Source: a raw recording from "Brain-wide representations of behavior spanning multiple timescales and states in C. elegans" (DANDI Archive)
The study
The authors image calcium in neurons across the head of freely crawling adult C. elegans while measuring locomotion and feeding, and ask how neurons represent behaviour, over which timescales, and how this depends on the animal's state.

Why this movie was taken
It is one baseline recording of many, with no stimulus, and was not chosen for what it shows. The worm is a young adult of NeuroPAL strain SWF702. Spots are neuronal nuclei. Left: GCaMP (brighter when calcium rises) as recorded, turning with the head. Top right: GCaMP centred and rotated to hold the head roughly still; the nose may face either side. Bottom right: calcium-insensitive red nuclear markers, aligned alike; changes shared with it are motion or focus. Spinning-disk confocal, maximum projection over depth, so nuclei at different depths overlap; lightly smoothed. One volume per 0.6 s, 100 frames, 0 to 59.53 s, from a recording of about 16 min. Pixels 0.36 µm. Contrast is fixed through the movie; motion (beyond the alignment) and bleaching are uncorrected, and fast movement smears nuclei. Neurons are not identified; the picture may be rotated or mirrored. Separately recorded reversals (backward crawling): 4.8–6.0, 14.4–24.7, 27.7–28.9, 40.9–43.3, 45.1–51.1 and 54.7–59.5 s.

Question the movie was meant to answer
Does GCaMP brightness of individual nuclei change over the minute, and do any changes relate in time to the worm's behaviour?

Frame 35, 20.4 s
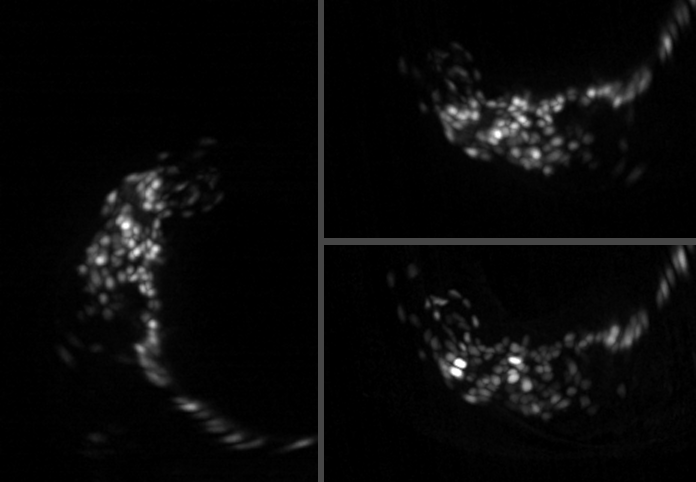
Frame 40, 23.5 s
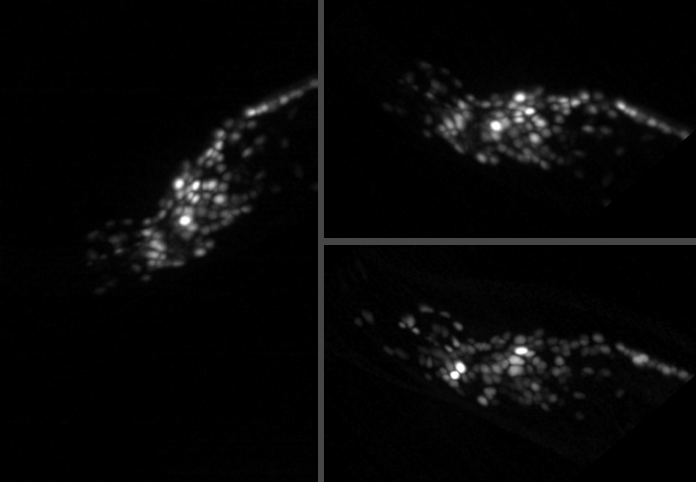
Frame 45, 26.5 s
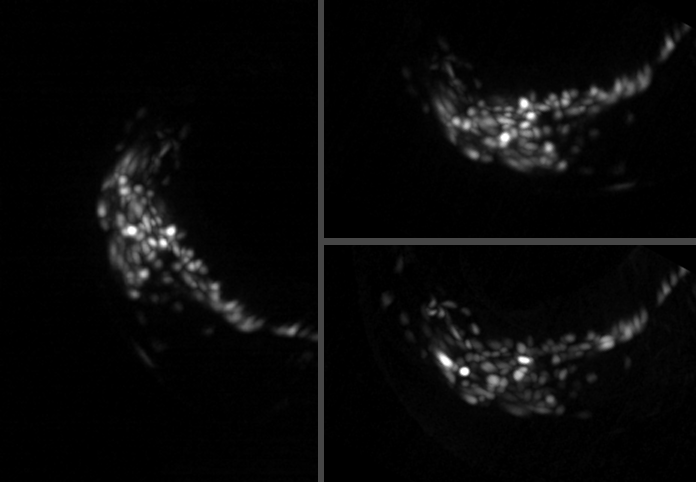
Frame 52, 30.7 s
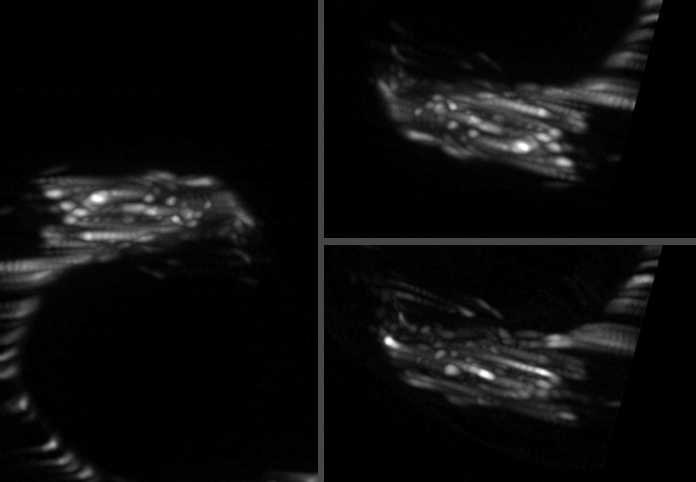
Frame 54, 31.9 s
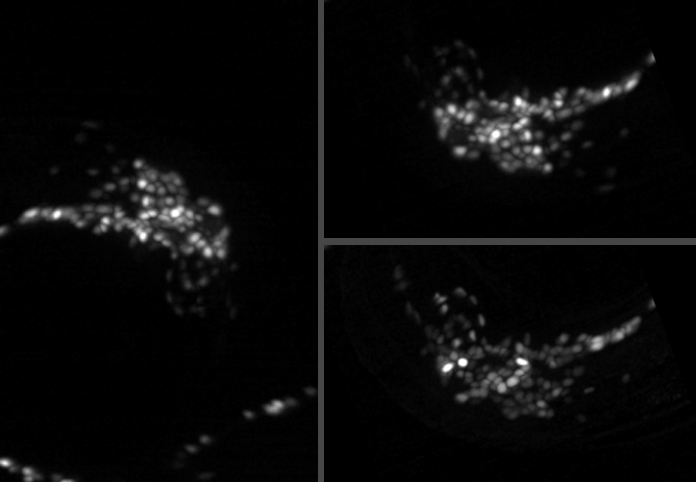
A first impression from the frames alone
A slow nucleus seems to need several seconds of backing, then keeps a trace of it. Seen: GCaMP climbs from about 18.6 s, some 4 s into the 10 s reversal, and from about 47.5 s in the 6 s reversal. It stays dim in the isolated 1.2 s (4.8-6.0 s) and 2.4 s (40.9-43.3 s) reversals. Red signal does not follow. Known: AVA-type reversal neurons usually rise near reversal onset, and their calcium can outlast backing. Inference: the cell may integrate reversal duration, or have a threshold for it, and hold a short memory of recent backing. A slow nuclear sensor on a fast reversal neuron is the plain alternative, and only two clear rises support the threshold.

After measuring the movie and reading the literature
Worm neuron ramps up slowly while backing up
In one worm, a nerve cell on the belly side of the head brightened slowly during two of two long isolated bouts of backing, showed no clear change in two of two short ones, and faded over several seconds; whether it truly needs a minimum backing time is untested.

What could not be tested comes first. The cell is unidentified, the other worms' nuclei are not shown to be the same cell, and one minute with six reversals cannot separate a duration threshold from a slow ramp read through a nonlinear sensor.

What is seen: one nucleus on the ventral edge, with its own red marker, brightens during two of two long reversals that start from a low level and shows no measurable slope around two of two isolated short ones. In the ten-second reversal the climb is detected after about four seconds; in the six-second reversal after 1.2-1.8 s. The early stretch of the long reversal rests on four usable frames, and its ratio is slightly raised (1.32 against 1.23), so a small early rise is possible. Red from the target also rises by 30-40%.

Could the picture have made this? Clipping flattened the plateau: ignoring clipped pixels, the peak declines gradually over about 15 s. Depth projection may add overlapping light, and smear removed key frames. Neither easily explains a ratio rise from 1.23 to 2.0.

In this worm a fast neuron blurred over 1-3 s fits poorly; 10-16 s fits best. A hard threshold and a sensor curve without one fit almost identically (R2 0.947 and 0.944). Held-out prediction is mixed (0.62-0.82), and models over-predict after the 2.4 s reversal.

In four of five other movies a ventral-margin nucleus ramps in long reversals, one weakly; in the fifth an interior nucleus does. They were picked for matching slow reversal signals, without a shuffled control. Their time constants are shorter, 2.6-9.5 s at the margin, so the long trace does not repeat. Reversals of 3.6-4.8 s give partial rises (0.21-0.57 of range). None of four reversals under 2.5 s at margin nuclei crosses 20% of range, but the measure's noise is about that large. This neither supports nor refutes a threshold.

The likeliest account is a slowly ramping reversal interneuron, perhaps AIB. Cause, mechanism and identity are inferred. The nearest paper opened, PMC7338056, reports AIB calcium ramping through reversals in freely moving worms and set aside reversals under 1.5 s as noisy; SAAV ramps too (PMC13246447). The source paper could not be opened. What remains beyond these is a single unidentified nucleus's silence in two short reversals and its slow fade. Identification and full-length unclipped traces would decide it.

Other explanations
1. True threshold on reversal duration, about 20%. For: 0 of 2 isolated short reversals in the main worm, and 0 of 4 under 2.5 s at ventral-margin nuclei elsewhere, give a clear rise; threshold models fit slightly best. Against: Hill n=2.5 without threshold fits equally; lag is 1.2-1.8 s in the 6 s reversal, so no fixed wait; an interior nucleus in 16049363 rises 0.40 with a 1.2 s reversal, although it does not for 1.8 s (-0.30). Not decidable here.

2. Fast AVA-type neuron through a slow nuclear sensor, about 8%. Against: 1-3 s filters fit badly in the main worm. For: 2.6-3 s fits well in 16049384 (R2 0.92-0.93).

3. Turning or head posture (RIV, SMDV, SAAV), about 7% as driver. For: the decay coincides with the head straightening at 34-40 s, and the record notes many omega turns. Against: a rough curvature proxy correlates 0.10 with GCaMP, and the cell is dim at 0-14 s in much the same bend as at 25-33 s. Turns were not scored. SAAV stays possible as an identity.

4. Inverse velocity, about 3%. Binned velocity gives R2 0.36-0.62 against 0.82-0.95 for reversals, but 3 s bins make this an unequal test.

5. Projection overlap, depth or clipping as the whole account, about 2%; own red marker, ratio rise and a masked fit rising about 2.5-fold speak against it.

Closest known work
Nearest: PMC7338056 (Wang et al., eLife 2020; passages opened). AIB calcium ramps from reversal start to end in freely moving worms (23 + 36 spontaneous reversals before two transition types; nine animals for ramping rates); reversals under 1.5 s were set aside because some had negative ramping rates and slopes were noisy. Same: slow ramp in reversals, unclear signal in very short ones. Differs: identified cell; no duration threshold or after-trace in the passages read. It cites Kato 2015, Laurent 2015 and Luo 2014 for AIB ramping (not opened).

PMC13246447 (Kramer et al. 2026; passages): SAAV ramps in reversals; RIM aligned to reversal start and split by reversal length. Differs: other named cells, turn direction is the focus.

PMC8570696 (Sordillo and Bargmann 2021; passages): AIB, AVA and RIM active in reversals, AIB also in turns. Differs: no duration threshold in the passages read.

PMC13277833 (Baskoylu et al. preprint; passages): neurons integrating repeated aversive stimuli. Differs: sensory history, not backing time.

Left as new: only one unidentified nucleus that gave no clear response to 2 of 2 isolated short reversals and faded over about 15 s, in one minute.

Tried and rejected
- First tracking lost the target in frames 57-71; repaired with hand-set frame-specific offsets and checked by eye.
- First optical-flow traces were jumpy. With a better reference frame the same screen put the known target first in the main movie (r 0.87), so it finds a visible case; but it also selects for slow reversal correlation, and no shuffled null was run.
- Clipping as cause of the held plateau: partly true; replaced by a masked fit.
- Head curvature (r 0.10) and binned velocity rejected as main drivers, with coarse measures.
- Free amplitude per reversal: poor optimum, not used.
- Main-movie lag in a check (0.6 s for the long reversal) comes from the cruder flow trace with dropped frames and disagrees with direct tracking (4.2 s); direct tracking preferred, disagreement noted.
- Claim in my first version that other worms' graded responses argue against a threshold: withdrawn, since the short-reversal values lie at the measure's noise floor.

